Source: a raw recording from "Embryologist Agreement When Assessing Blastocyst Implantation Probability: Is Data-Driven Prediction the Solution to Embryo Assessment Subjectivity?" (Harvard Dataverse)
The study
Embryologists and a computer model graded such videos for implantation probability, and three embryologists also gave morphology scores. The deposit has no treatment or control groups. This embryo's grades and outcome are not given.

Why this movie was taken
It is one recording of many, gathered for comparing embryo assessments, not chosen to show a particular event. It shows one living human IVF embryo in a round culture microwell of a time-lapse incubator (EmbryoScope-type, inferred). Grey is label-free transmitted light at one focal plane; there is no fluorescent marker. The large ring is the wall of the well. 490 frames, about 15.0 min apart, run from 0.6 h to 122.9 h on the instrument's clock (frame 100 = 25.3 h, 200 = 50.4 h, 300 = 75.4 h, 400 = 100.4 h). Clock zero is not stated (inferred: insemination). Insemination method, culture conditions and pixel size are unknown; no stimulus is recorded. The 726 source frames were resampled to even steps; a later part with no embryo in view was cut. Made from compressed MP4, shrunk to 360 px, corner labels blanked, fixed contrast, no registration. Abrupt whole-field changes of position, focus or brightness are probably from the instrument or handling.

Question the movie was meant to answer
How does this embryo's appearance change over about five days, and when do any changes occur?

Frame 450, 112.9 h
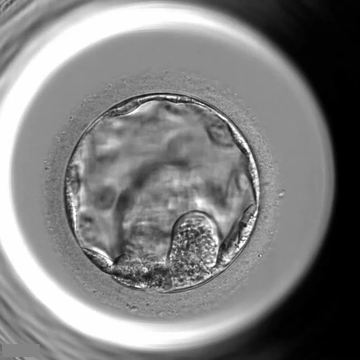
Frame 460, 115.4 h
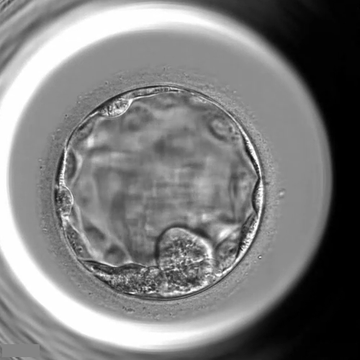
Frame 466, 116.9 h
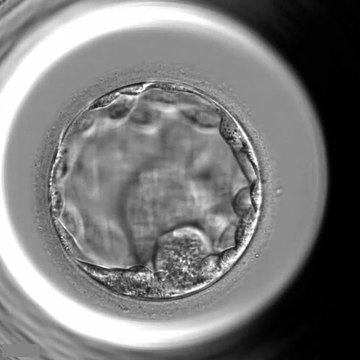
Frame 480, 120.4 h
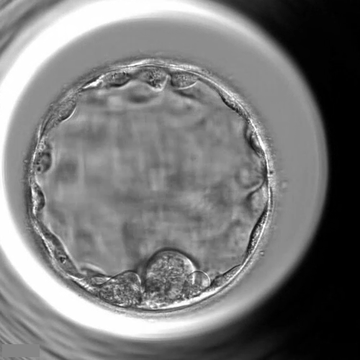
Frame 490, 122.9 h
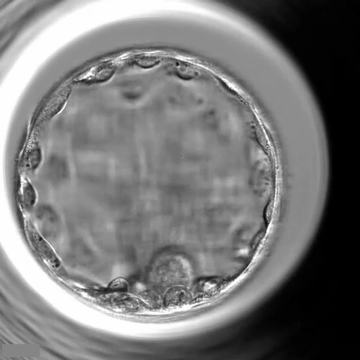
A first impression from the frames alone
A coarse granular lobe grows inward beside excluded debris, against lumen pressure. Frames: a granular body domes inward from about 108.9 h, is a tall smooth lobe by 112.9 h, and later belongs to a cluster with small rounded bodies. Its texture resembles the neighbouring debris. Known: embryonic epithelia, including mouse trophectoderm, can engulf dying cells. Inference: trophectoderm may be enclosing debris and carrying it inward; alternatives are a swelling cell, material pushed inward by the tight zona, or part of the inner cell mass. Origin and viability are not visible.

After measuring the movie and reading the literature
Granular lobe rises from blastocyst wall beside debris
In one human IVF embryo a large granular lump rose from the wall into the cavity beside a degenerate-looking excluded cell, and its position suggests the embryo's own cells rather than swallowed debris, though its identity could not be tested.

The tests that would settle this finding, a z-stack with membrane and lineage markers, cannot be run on one archived focal plane. Within that limit, a granular lobe does rise into the cavity in 1 of 4 embryos, and the evidence does not favour engulfed debris.

Two coarse-granular neighbours lie at the lower wall before the lobe exists. One is a body left outside after compaction (about 81 h on), which loses its clear cell outline around frames 372-375 and then lies as a granular lens against the zona. The other is a zona-apposed compartment of the embryo at the lower right. Unwrapped around the embryo, they occupy separate angles, with a gap and later a small intermediate compartment between them. The wall on the embryo's side thickens from 104-106 h, and the lobe is distinct at 108-109 h. It rises from 36 to 78 px by 114.6 h and is about 59 px by 119 h. The debris lens stays and loses about a fifth of its outlined area. Lobe texture matches debris, but equally the wall compartment and the early inner mass, so it says nothing about origin.

'Against lumen pressure' is untested. Most of the rise coincides with a plateau of embryo radius near 100 px, and the lobe becomes lower as radius grows to 134 px. Against a simple link, the first thickening occurs while radius is still growing, the radius fit scatters by several px, and this is one embryo.

What the lobe is stays open: wall cell or group about 45%, inner cell mass margin about 38%. The first rests on position. Against it, the earlier wall compartment is too small in section (862 against 2700-3360 px2) and must slide as well as thicken; the bright band below the lobe is not good evidence of a closing layer, since a similar edge lines the wall earlier. The second rests on a blurred mass adjoining the lobe and on later internal septa. Some debris uptake is possible, since the intermediate compartment is no longer separate by 445-451; engulfment as the main cause gets about 7%. Movement through the focal plane may exaggerate onset and size.

None of three other embryos shows a matching lobe, but only one expands fully. The record is silent and the paper was unavailable. The nearest opened paper reports engulfment or extrusion of apoptotic cells in mouse blastocysts; excluded cells in human embryos are also known. What remains new is one lobe's time course.

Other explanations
1) Margin or knob of the inner cell mass in profile, about 38%. For: a broad out-of-focus mass with a dark curved edge adjoins the lobe through at least frame 470; by 471-486 the lobe looks multicellular with internal septa; at 120-123 h it is the only compact clump in focus. Against: it reaches the zona, and the blurred mass has its own edge away from the lobe. 2) Engulfment or inward carriage of debris, about 7%. For: the intermediate granular compartment (422-438) is no longer separate by 445-451, and debris area falls about 20%. Against: loss is far smaller than lobe gain even allowing for the outline caveat, debris persists behind a boundary, onset is on the far side of the intermediate compartment. Texture fails as a test: autocorrelation at 1 and 2 px is 0.65-0.71/0.17-0.26 (lobe, 438-463), 0.64-0.70/0.20-0.37 (debris), 0.64-0.70/0.11-0.27 (wall compartment), 0.63-0.72/0.17-0.30 (early in-focus inner mass). 3) Swelling or dying wall cell going inward: a variant of the leading reading, not separable from it here. 4) Squeezing by a tight zona, about 5%: the lobe is lower, not higher, during the later expansion. 5) Mainly focus change or rotation, about 5%: the height rises over about 6 h with debris nearly in place, but one plane cannot exclude a contribution.

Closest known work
Nearest opened: PMC8085119 (passages): apoptotic cells in mouse blastocysts are engulfed by neighbours or extruded to perivitelline space; isolated dead cells lie in the blastocoel; cites particle uptake by human trophectoderm. Same: dead cells next to trophectoderm. Differs: labelled mouse blastocysts, no tracing of a large lobe. PMC13641924 (passages): outer cells of Tead4-knockdown mouse blastocysts move inward; differs in species, perturbation and destination. PMC10772106 (passages): human time-lapse morulae with excluded or extruded cells; covers the excluded body, not the lobe. PMC7539487 and PMC10310642, passages: debris expelled from human blastocysts; debris stays outside. PMC13059644 (passages): scores inner-mass and trophectoderm fragmentation and collapse; no single lobe traced. Left as new: only the time course of one lobe in one embryo.

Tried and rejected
Automatic texture segmentation failed: it took in the lumen, so its areas and heights are not used; only the radius fit is. The circle fit is wrong before about frame 402, lies a few px outside the tissue, and jumps between 440 and 463 (98-109 px, including a rise at 456-460 and a drop at 462-463), so heights carry that error. Texture as a marker of origin does not discriminate; the same measure does distinguish a blurred region (0.85-0.88 at 1 px), but that is a focus difference and no positive control for tissue type. Searches for inward-going human trophectoderm or multiple inner masses found no match; one last search could not be run.

